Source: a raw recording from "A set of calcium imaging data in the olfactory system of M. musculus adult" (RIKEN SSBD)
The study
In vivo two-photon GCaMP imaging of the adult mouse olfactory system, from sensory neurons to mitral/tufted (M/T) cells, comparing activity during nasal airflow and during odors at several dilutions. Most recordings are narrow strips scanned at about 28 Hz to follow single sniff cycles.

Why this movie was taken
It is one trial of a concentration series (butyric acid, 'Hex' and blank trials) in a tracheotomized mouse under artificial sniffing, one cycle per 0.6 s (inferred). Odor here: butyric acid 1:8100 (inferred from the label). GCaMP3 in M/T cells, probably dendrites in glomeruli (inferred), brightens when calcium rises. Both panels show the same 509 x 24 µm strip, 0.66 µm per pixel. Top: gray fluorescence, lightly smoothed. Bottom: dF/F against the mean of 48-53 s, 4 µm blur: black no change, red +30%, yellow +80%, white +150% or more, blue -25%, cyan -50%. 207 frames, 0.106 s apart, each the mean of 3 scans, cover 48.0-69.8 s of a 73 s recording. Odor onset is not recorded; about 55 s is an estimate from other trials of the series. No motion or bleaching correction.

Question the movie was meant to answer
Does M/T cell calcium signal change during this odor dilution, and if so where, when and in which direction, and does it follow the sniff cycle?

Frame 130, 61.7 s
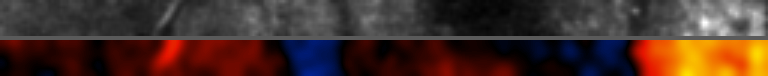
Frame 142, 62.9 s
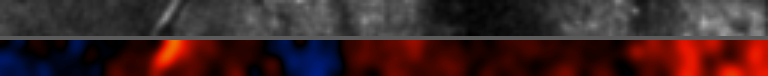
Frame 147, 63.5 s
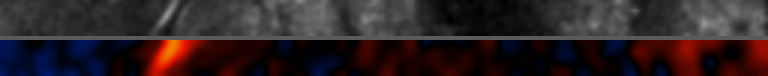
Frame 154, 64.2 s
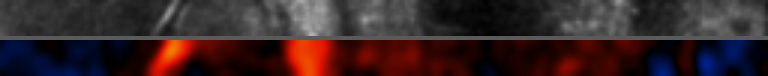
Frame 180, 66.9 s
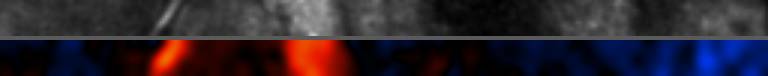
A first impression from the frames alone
One process stays bright for at least 8 s after its neighbours return to rest. Frames: the process follows the far-end response to high dF/F and fades to about 25% by 61.7 s. It then rises again to about 43-48% while tissue on both sides is near or below zero, and is still raised at 69.8 s. Notes report sniff-paced pulsing and no late rise in a blank. Inference: a single dendrite passing through, possibly from a cell with persistent firing or belonging to another glomerulus. Its raw image has a bright line next to darker lines, so slow odor-evoked vessel dilation or a focal shift bringing a fine process into focus is a serious rival. The slow time course suits that rival, whereas the sniff-rate pulsing suits calcium.

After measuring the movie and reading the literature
One nerve process re-activates after the smell ends
In the smell centre of one mouse's brain, a thin process lit up again, pulsing with each sniff, after butyric acid apparently stopped: this happened in 3 of 3 butyric acid trials and not in the 1 odor-free trial, but the tissue beside it stayed near rest throughout in only 1 of the 3.

First, what could not be tested: odor end was not logged, and there is no vapour trace, z-stack or structural label. Cause and cell identity therefore stay open.

A thin oblique process lies at the edge of the glomerulus at the far end of the strip and fires with it during butyric acid. The glomerulus drops at about 61.4 s, which I take as odor end. The process falls to +63% at 61.9 s, climbs again to +112% and is still near +107% around 69 s, pulsing with each sniff, while the mean of both flanks stays near rest. The first reader was right that it is raised; it is a re-activation, about twice as large as the blurred map shows.

The re-rise occurs in 3 of 3 butyric acid trials (+124, +102, +87%), with 9 of 9 late one-cycle windows above baseline in each, and 0 of 9 in the blank. Hex leaves a weak +12%. Isolation is narrower: only the 1:8100 trial keeps the neighbours near rest throughout. In the other two the far glomerulus rebounds as well, and in 1:900 the left flank reaches +97% after 67 s. Even in 1:8100 the glomerulus' sniff phase has not returned to baseline. All is one mouse, one field, one trial per condition.

Could processing create it? Averaging 3 scans gives about 5.7 frames per sniff, enough to follow the cycle but blunting peaks; it cannot make a rise lasting seconds. Blur lowers the size. The clip starts at 48 s and ends at 69.8 s, so full duration is unseen. The strip is one optical plane; movement within it of up to 3 px would change the line by at most +2%, and the line does not narrow, but axial focus is untested. A parallel line 7 um away rises 24% even in the blank, so a small non-odor effect exists nearby. I judge calcium about 85% likely.

Sniff timing bears on cause. Against a reference glomerulus, the line pulses late at -61 to -78 degrees in 3 of 3 trials, not at its clean-air phase (-21 to -33). In 2 of 3 this lies between air and odor phases. That suggests faint lingering odor, as does the near-end glomerulus outlasting odor end. Yet that glomerulus' late phase does not match its odor phase, and the process dips before rising with no delay at higher concentration. Lingering odor (45%) and rebound (40%) are close.

The nearest paper opened, PMC8474650, reports on-plus-off output in 28 of 500 glomerular measurements; mitral off-responses are in PMC4219419. What remains is one process with its own timing. The source paper could not be opened.

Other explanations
1. CIRCUIT OR INTRINSIC REBOUND (about 40%). For: starts around apparent odor end in 3 of 3; a suppressed glomerulus recovers then (a check traces); mitral off-responses are known. A compact glomerulus rebounds later at its own air phase in 2 of 3 trials (26-33 deg late vs 21-23 deg), but not in 1:900 (-15, -9 vs 49), and also early at 84 deg in 1:2700. Against: the line does not return to its air phase in 3 of 3; a rebound that also changes phase is not excluded.
2. VESSEL OR FOCUS (about 8% as main cause). For: dark bands border the line; amplitude correlates with centre (0.73, 0.78, 0.32) and, in 2 of 3, width (0.85, -0.15, 0.84); the parallel line rises even in the blank. Against: a shift of up to 3 px gives at most +2%; width does not narrow as sharper focus would predict; sniff-rate motion is 0.04 px or less in the main movie. Axial focus is not directly testable.
3. BLEED FROM NEIGHBOURS (under 5% in the main movie). Flanks are near rest. In 1:900 after 67 s bleed cannot be excluded, as the left flank reaches +97%.
4. INDICATOR DECAY OR BLEACHING (under 2%): cannot give fall, re-rise and new sniff transients.
5. Passing dendrite versus cell of the far glomerulus: cannot be told. During odor the line closely follows that glomerulus.

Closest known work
Nearest opened: PMC8474650 (passages): 28 of 500 glomerular M/T output measurements show both an on and an off response; complex dynamics not seen in the input. Same: on-plus-off output. Differs: whole glomeruli, no single process, no sniff phase in the passages read.
PMC4219419 (passages): two-photon GCaMP3; mitral cells occasionally show off-responses, none in almost 1000 external tufted cell-odor pairs. Differs: cell bodies, no sniff phase.
PMC3578271 (passages): off responses in 3% of responding juxtaglomerular cells, 2% of glomerular regions. Differs: other cell class.
PMC8059884 (passages): glutamate on M/T dendrites can return slowly to baseline after odor. Differs: no fall-then-rise in the passages read.
PMC3610170 (passages): apparent offset responses from sniff bursts in awake mice. Differs: here sniffing is artificial at a steady 1.67 Hz.
PMC5890244 (passages): diverse timing of sister cells, first sniff only. PMC5719977, PMC6397952, PMC7073388 (passages): no matching passage.
Left as new: one process, its re-rise in 3 of 3 butyric acid trials with a sniff phase different from its air phase, while its glomerulus mean is at rest in 1 of 3.

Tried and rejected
Movement as main cause: line fits, whole-zone intensity, blank, and shifted baseline image. A steady 8 s plateau: replaced by fall, re-rise and, by the last second, slow decay (120 -> 111%, 114 -> 86%, 99 -> 63%). Dilution-graded delay of the line: not seen. Isolation from neighbours as a general rule: 1 of 3 only. An odor-exclusive reading: weakened, because Hex leaves +12%. Flank-subtracted Hex and blank values, and fitted widths there, in checks are biased by about 2.5 px offset in both axes; checks replace them. Bootstrap errors in a check rest on 2-4 blocks and the high R in a check on overlapping windows; neither is a strong statistic. A check failed on an import.

